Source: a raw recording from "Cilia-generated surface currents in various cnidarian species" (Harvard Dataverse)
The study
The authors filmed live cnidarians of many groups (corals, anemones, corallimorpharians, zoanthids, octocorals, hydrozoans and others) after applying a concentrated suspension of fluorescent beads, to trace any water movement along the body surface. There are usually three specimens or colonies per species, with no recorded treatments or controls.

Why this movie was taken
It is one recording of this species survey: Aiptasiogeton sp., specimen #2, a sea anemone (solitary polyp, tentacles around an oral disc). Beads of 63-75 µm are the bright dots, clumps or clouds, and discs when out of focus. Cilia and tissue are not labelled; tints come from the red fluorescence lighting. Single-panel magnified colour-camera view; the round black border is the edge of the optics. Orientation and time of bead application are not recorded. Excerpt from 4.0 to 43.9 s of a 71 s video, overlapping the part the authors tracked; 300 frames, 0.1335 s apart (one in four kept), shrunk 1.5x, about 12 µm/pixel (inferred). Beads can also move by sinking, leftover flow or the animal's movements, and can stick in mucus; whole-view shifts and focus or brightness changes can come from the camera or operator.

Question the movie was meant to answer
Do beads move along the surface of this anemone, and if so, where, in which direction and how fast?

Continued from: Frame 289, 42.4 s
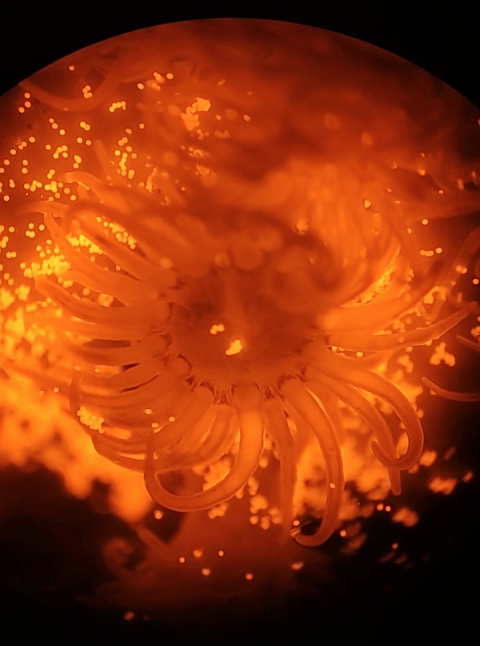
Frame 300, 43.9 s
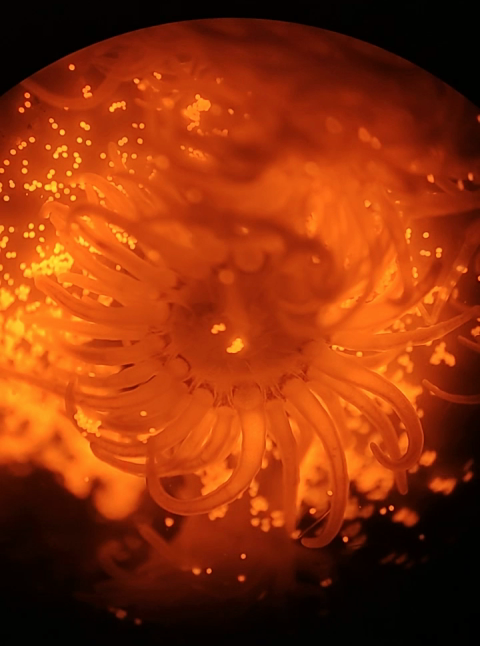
The water around the polyp is sheared, while transport on its disc has all but stopped. Beneath the crown, sharply focused beads pass along the polyp at about 0.2 mm/s, while others beside them go the opposite way at 0.1-0.15 mm/s. The single smooth current I described in the last note was therefore too simple. Probably these are layers at different depths, or an eddy, which strokes of this polyp's or its neighbour's tentacles, or residual flow, could produce without cilia.

Over the crown, one bead slides outward and sideways across the tentacles by about 0.4 mm (0.3 mm/s), passing two almost stationary beads before it reaches a gap between tentacles. The slow beads are probably held by adhesion or mucus. A soft round body, probably a bead above the focal plane, moves from the far tentacle bases toward the disc at about 0.13 mm/s, opposing outward clearing.

The mid-disc clumps barely shift, and the enclosed clump edges outward under 0.1 mm. The hooked tentacle swings its tip slightly; the fine line beside it may be a mucus strand. No ingestion is visible.

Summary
The *Aiptasiogeton* polyp stayed expanded and cleared most of the bead load from its oral disc within about 25 s, without visibly feeding. At 4.0 s a loose bead patch stretched from mid-disc to the tentacle bases. By 9.2 s it had tightened into clumps, probably bound by mucus. These then left in pieces: lobes slid to and over the disc margin at 13.7-18.9 s as the crown opened into a radiating fan, and the large clump split and departed at 21.7-24.8 s at 0.15-0.25 mm/s. Two small clumps remained close to the disc centre, one of them partly formed by beads that settled there at about 26 s, and had almost stopped by 43.9 s. The mouth itself was not resolved.

Tentacles bent, looped and lengthened throughout, presumably by muscle working against gut fluid. Curled tentacles enclosed one departing clump (24.8-27.0 s), drew it inward (28.7 s), then carried it outward (32.3-43.9 s). From about 22 s free, soft-edged beads drifted inward over the crown at 0.2-0.3 mm/s. Some crossed the disc, but many turned near its margin, sharpened and left outward at a similar speed. Clearing therefore probably combined surface transport, mucus binding, tentacle movement and water currents; cilia were not visible.

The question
The movie answers this largely. Beads do move along the surface: on the disc, clumps travelled mostly outward to and over the tentacle bases, in stop-start steps from about 0.05 mm/s (creeping) to 0.3 mm/s (sliding). The best evidence is 21.7-24.8 s, when successive pieces took a similar route while the disc moved too little to explain it, and 26-33 s, when several beads arrived soft over the crown, turned and left outward in sharper focus at 0.2-0.3 mm/s. The 19.1 and 28.7 s frames show the disc before and after most clumps left. Another specimen (#1) also lost a large disc clump outward over its tentacles. The cause stays unresolved: tentacle pushing (16.7 s), drift beneath the crown (42.4-43.9 s) and a probable neighbouring polyp moving its tentacles there (from about 32 s) leave sinking, stirring and residual flow possible. No delivery to the mouth was visible, but the last two clumps crept slightly inward after 37.4 s.

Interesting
1. Curled tentacles enclosed a bead clump but moved it away from the mouth. This could be capture followed by rejection of inedible material, or accidental trapping. Plastic alone need not be refused: in one study anemones ate most unflavoured PVC pellets [PMC12998434]. The enclosure is fairly clear; the purpose is uncertain. Offer food-coated and plain beads and compare their fates.

2. Soft-edged beads came inward over the crown, turned at the disc margin and went out sharper (about 26-33 s). An outward surface layer may lie beneath a return current, together forming a vortex that renews water over the disc. In the coral *Porites lutea*, vortices at the tissue surface vanish when cilia are arrested [PMC7200650]. The turns are clear; depth is inferred from focus, so confidence in the layering is moderate. Track small neutrally buoyant particles in three dimensions in still water, using relaxed polyps and, separately, polyps with arrested cilia.

3. Clumps shed pieces and stalled while free beads passed. Mucus may package particles, then release or anchor them as adhesion changes. The stop-start movement is clear; mucus is inferred. Label mucus with a fluorescent lectin, and compare bead movement after gentle mucus removal.

